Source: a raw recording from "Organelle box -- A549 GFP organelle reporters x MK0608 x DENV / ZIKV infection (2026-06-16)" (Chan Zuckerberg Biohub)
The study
Live A549 human lung adenocarcinoma cells carrying a GFP organelle marker and an mCherry virus reporter are filmed in 3D on a spinning-disk confocal, uninfected or infected with dengue (DENV) or Zika virus, with the antiviral MK-0608, which blocks viral genome replication, or its solvent DMSO.

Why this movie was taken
It is one of 16 fields of well D1 (dengue virus, MK-0608 30 uM); fields may overlap and are not independent replicates. Comparison wells are dengue with DMSO, and uninfected with either. Top left: GFP-SEC61B (endoplasmic reticulum), maximum projection that may miss part of the cells' depth. Top right: label-free phase, one plane. Bottom left: mCherry pAL40, a DENV infection sensor. Bottom right: merge, GFP green, mCherry magenta. From general knowledge, not the record, such sensors are anchored in the endoplasmic reticulum and move into the nucleus once cut by viral protease. Four frames at 0, 6, 12 and 18 h after the first, which was a few hours after virus addition; dose not given. Scale 0.353 µm per pixel. Gamma 0.7, fixed contrast; bright parts can saturate. No bleaching, drift or focus correction. Cells can move, divide or detach unseen between frames.

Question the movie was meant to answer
In dengue-exposed cells given MK-0608, what happens over 18 h to the sensor's location, the endoplasmic reticulum and the cells?

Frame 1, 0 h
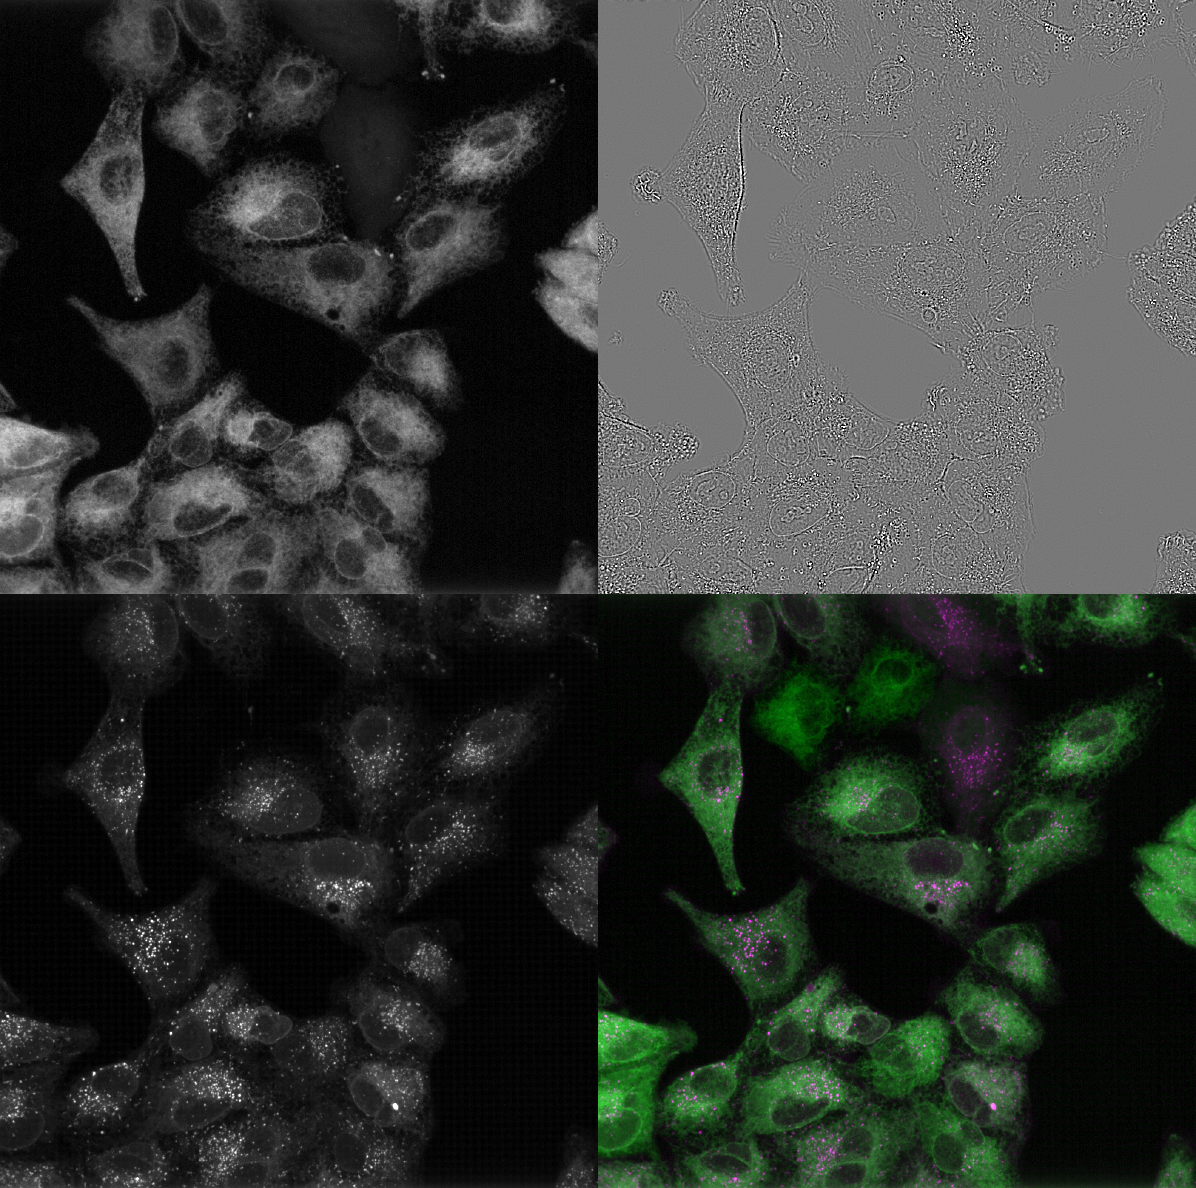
These A549 lung epithelial cells are a host for dengue virus, which translates its RNA genome on the endoplasmic reticulum (ER) and replicates it in remodelled ER membrane. SEC61B, part of the protein-translocation channel, marks that membrane. The pAL40 sensor is probably tethered there until the viral protease NS2B-NS3 cuts it and frees mCherry to enter the nucleus. MK-0608, from other work a nucleoside analogue that stops the viral polymerase, should leave entry and first translation possible but prevent genome amplification, so too little protease should accumulate to move much sensor.

At this early time the sensor looks uncut: most expressing cells have nuclei no brighter than their cytoplasm, with mCherry on the nuclear rim, in a faint cytoplasmic haze and in many juxtanuclear puncta. The puncta may be lysosomes holding acid-resistant mCherry, or sensor aggregates; no marker here decides. The ER appears normal, dense around the nucleus, continuous with its envelope and thinning to a lacy peripheral network. Cells are spread and attached, in islands with open space between them. Expression is uneven: two neighbouring cells carry SEC61B with almost no sensor, so they cannot report infection, and two others carry sensor with little SEC61B. An unmoved sensor cannot yet separate drug block from early infection or no infection.

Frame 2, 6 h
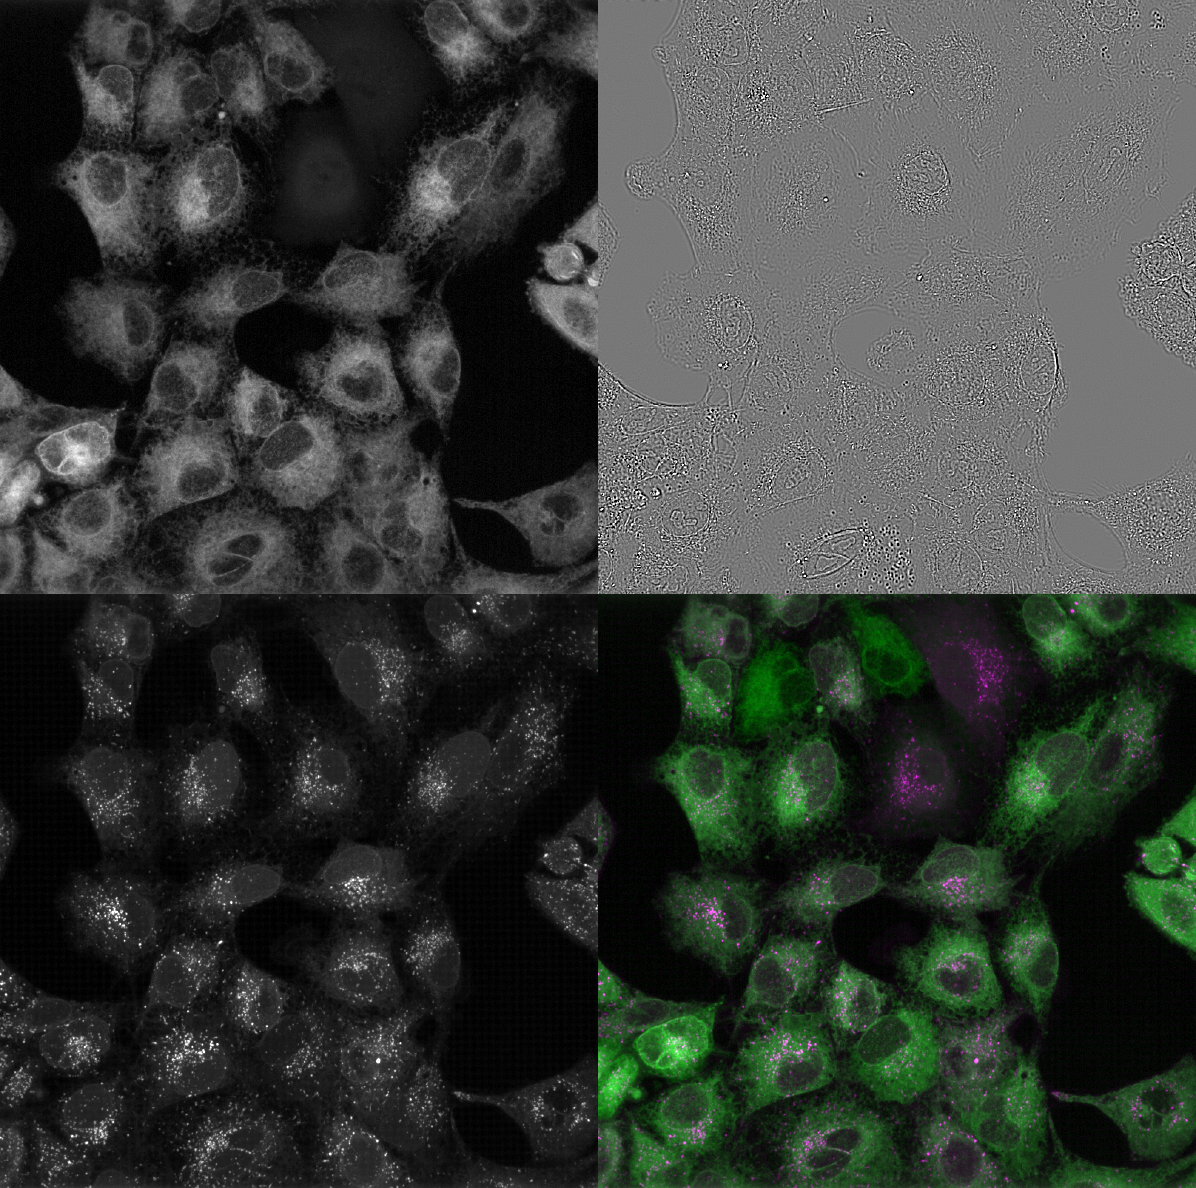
The A549 cells stay attached and motile without clear sensor activation, so there is still no sign of enough viral protease to release much mCherry. Puncta remain clustered beside the nuclei. Several nuclei carry a faint haze level with or slightly above their cytoplasm, but none reaches twice it, and some were level at 0 h, so this is weak evidence for cleavage. Uninfected cells look much the same. In dengue wells given only solvent, however, a sizeable minority of nuclei are already filled at this time, and in other work a similar ER-anchored dengue sensor began to move about 8 h after infection (PMC9640912). The unmoved sensor therefore fits MK-0608 holding back genome amplification and protease, although a difference in infection between wells is not excluded.

The SEC61B network keeps its nuclear envelope, dense juxtanuclear region and lacy periphery, with no new collapse or aggregation. Cells have spread and rearranged, partly filling the central gap; more are in view, through division or migration that happened between frames. At one island edge, a small rounded, SEC61B-bright cell may be in mitosis or dying. The sensor-poor pair and the SEC61B-poor pair persist, as expected of stable expression differences.

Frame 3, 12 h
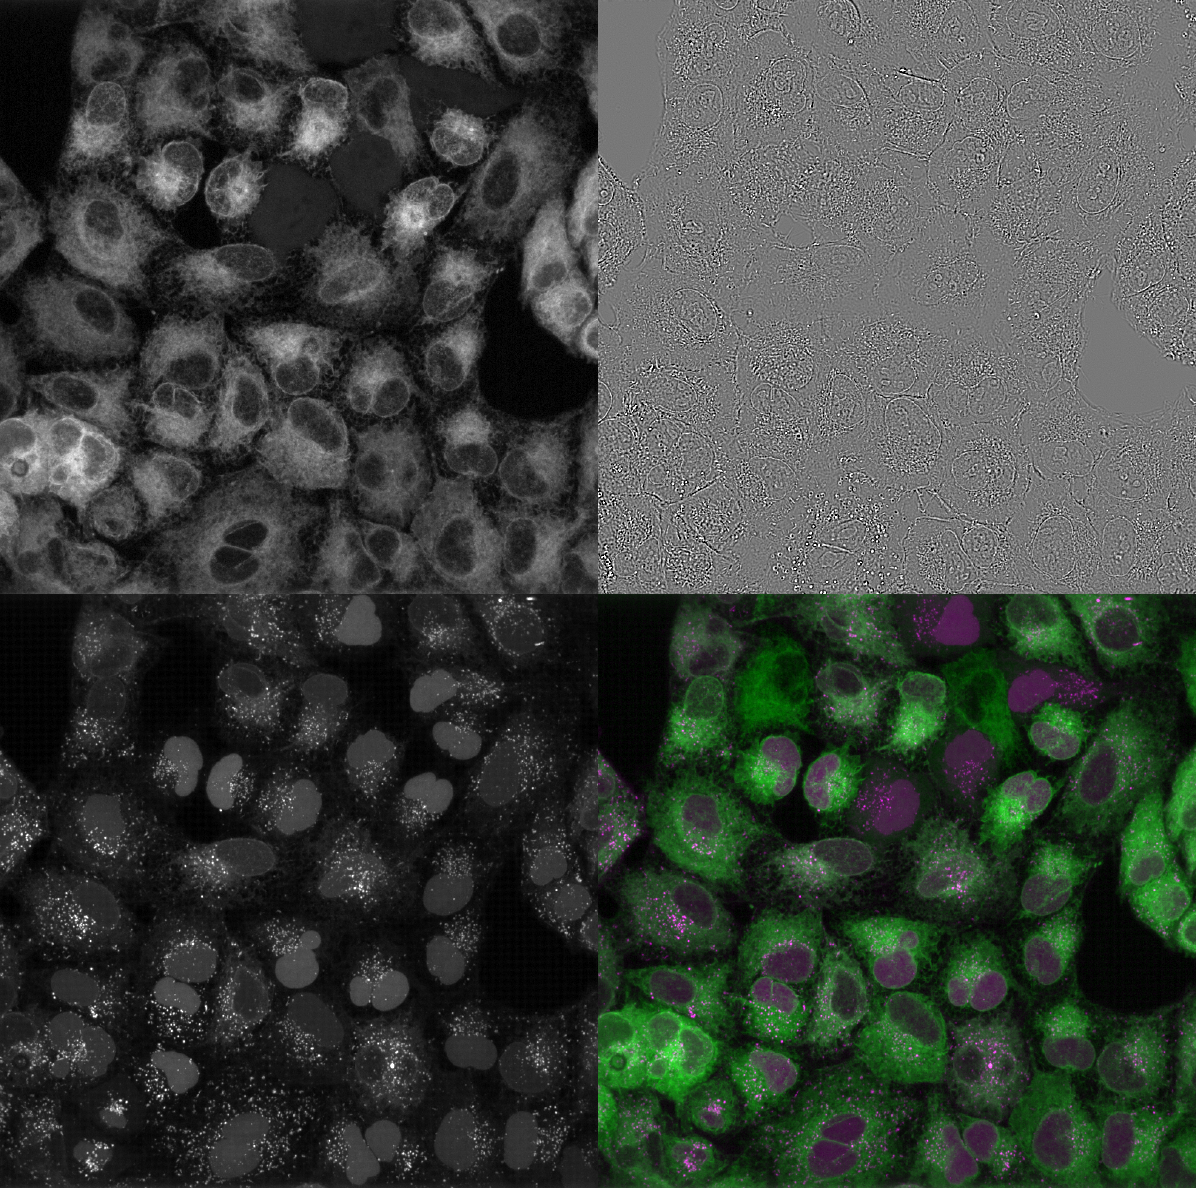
The sensor has now been released in many cells, so MK-0608 has probably not kept viral protease below the cutting threshold here. In about 31 of 44 scored nuclei mCherry is more than twice as bright as in the nearby cytoplasm, whereas at 6 h none clearly was. Neighbours with rim and cytoplasmic signal remain, suggesting infection is asynchronous. The early block now looks more like a delay: dengue-exposed cells given solvent have more and brighter filled nuclei at this time, while uninfected cells given MK-0608 mostly keep the sensor out of the nucleus, which argues against drug-induced or nonspecific release. Incomplete inhibition, or translation of many incoming genomes, could explain the escape; in other work the compound half-inhibits flaviviruses at 5-15 µM (PMC4862633), not far below the dose here. Puncta persist, so this mCherry pool has not been emptied.

Several activated cells are compact, with bright SEC61B concentrated beside a kidney-shaped or lobed nucleus; across the field dense ER patches are not yet more numerous. In other work, Zika and dengue gather ER into perinuclear replication compartments (PMC10754076), but SEC61B cannot identify them, and lobed nuclei also occur in uninfected cells, so crowding or abnormal division could contribute. Four SEC61B-poor cells, possibly including daughters of the earlier pair, also have filled nuclei, arguing against GFP bleed-through. The population is denser and mostly attached.

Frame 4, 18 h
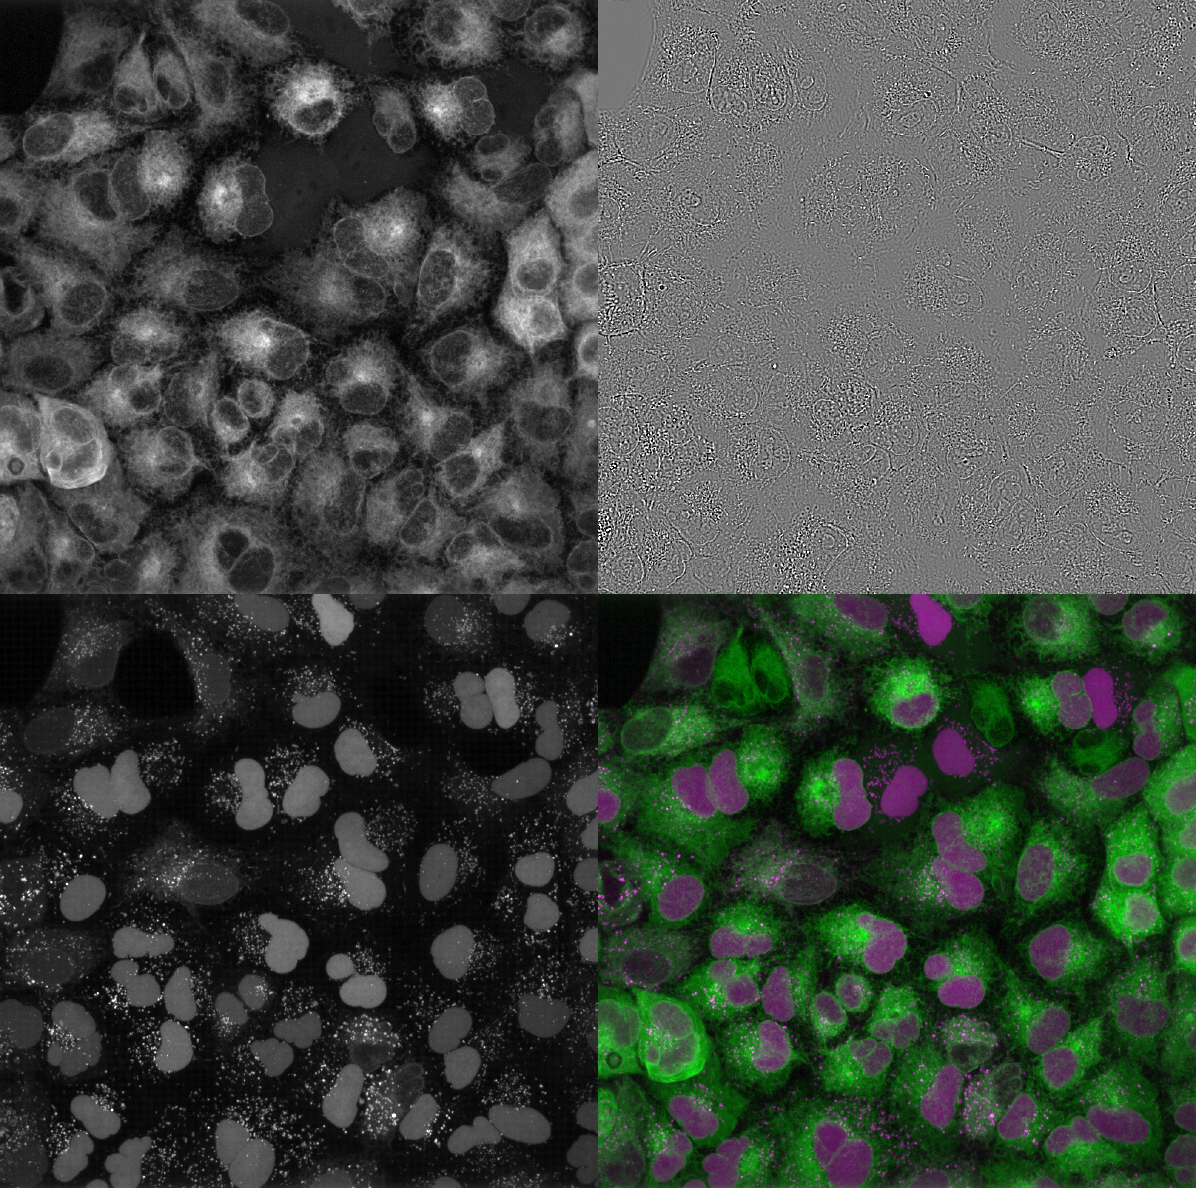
Sensor release has spread to a large majority of visible sensor-expressing cells and deepened: in about 48 of 55 scored nuclei mCherry exceeds three times the nearby cytoplasm, and the typical nucleus is about 1.8 times as bright as at 12 h, with little haze left in many cytoplasms. Continued cleavage and nuclear import would do this, so viral protease probably kept acting despite MK-0608. Uninfected cells given MK-0608 still show no comparable shift. A minority of cells still hold sensor on the ER and nuclear rim, probably infected late or not at all. Sensor-poor cells now number four, plausibly through division, and their dark nuclei further exclude GFP bleed-through.

In many activated cells, SEC61B membrane gathers into a dense juxtanuclear hub, often facing a nuclear concavity, with a thinner periphery. Uninfected fields do not gain such hubs, whereas dengue fields given solvent have more and brighter ones, so infection is the likely cause and the drug may have delayed it. Whether the hub presses on the nucleus is less clear: some filled nuclei stay oval, and lobed nuclei also occur without virus. Puncta persist around the hub, with no clear change in size or clustering. Most cells remain attached, without widespread death visible.

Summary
Dengue RNA is translated on the ER, where the NS2B-NS3 protease should cut the sensor and free mCherry to enter the nucleus. MK-0608 should block genome copying and so limit protease. At 0 h the A549 cells hold the sensor on the nuclear rim, in a cytoplasmic haze and in juxtanuclear puncta, with a lacy SEC61B network. At 6 h release is still not clear. By 12 h mCherry fills about 31 of 44 scored nuclei, so the onset falls between 6 and 12 h in many cells. By 18 h about 48 of 55 are strongly filled, and the typical nucleus is about 1.8 times as bright as at 12 h; a minority still show rim and cytoplasmic sensor. SEC61B membrane gathers into juxtanuclear hubs, in several activated cells at 12 h and many at 18 h, often beside indented or lobed nuclei. The population becomes denser, through division or migration between frames, and most cells stay attached.

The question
In this field, the sensor moves from ER and cytoplasm into most nuclei despite MK-0608 (absent at 6 h, clear at 12 h, stronger at 18 h). The ER is remodelled from a spread network into hubs in many activated cells, and the cells crowd without widespread visible death. Comparison wells help explain this. Uninfected cells, with or without drug, show no comparable sensor shift, so viral protease that escaped the drug is the likeliest cause. In two dengue-solvent fields, release is already under way at 6 h and stronger at 12 h, and the hubs are more numerous and brighter by 18 h. A second drug-treated dengue field is also late. MK-0608 therefore probably delayed the infection programme without stopping it. The sensor measures neither genome replication nor infectious virus, and a few fields from single wells cannot exclude differences in dose between wells.

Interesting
1. ER hubs sit in nuclear concavities in many sensor-activated cells at 18 h, whereas several holdouts keep spread ER. In other work, Zika and dengue concentrate ER in perinuclear replication compartments (PMC10754076). The hubs' link to infection is fairly sure, since uninfected fields do not gain them; pressure on the nucleus is a guess, because some filled nuclei stay oval and lobed nuclei occur in uninfected cells. Test by scoring nuclear shape across wells, staining for NS3 or double-stranded RNA with lamin, and imaging more often.

2. Puncta persist after nuclear filling, with nearly unchanged size and clustering, and uninfected cells have them too. They may be a lysosomal mCherry pool that viral protease cannot reach; mCherry is known to keep fluorescing in lysosomes (PMC3931630). Persistence is clear, identity unknown. Test with LysoTracker or LAMP1, and a protease-resistant sensor.

3. SEC61B-poor cells include some of the brightest activated nuclei at 12 and 18 h. They may express more sensor, or a low GFP-SEC61B level may favour infection. With few, possibly related cells, I am unsure. Test by sorting on GFP level and measuring viral RNA, with sensor level matched.

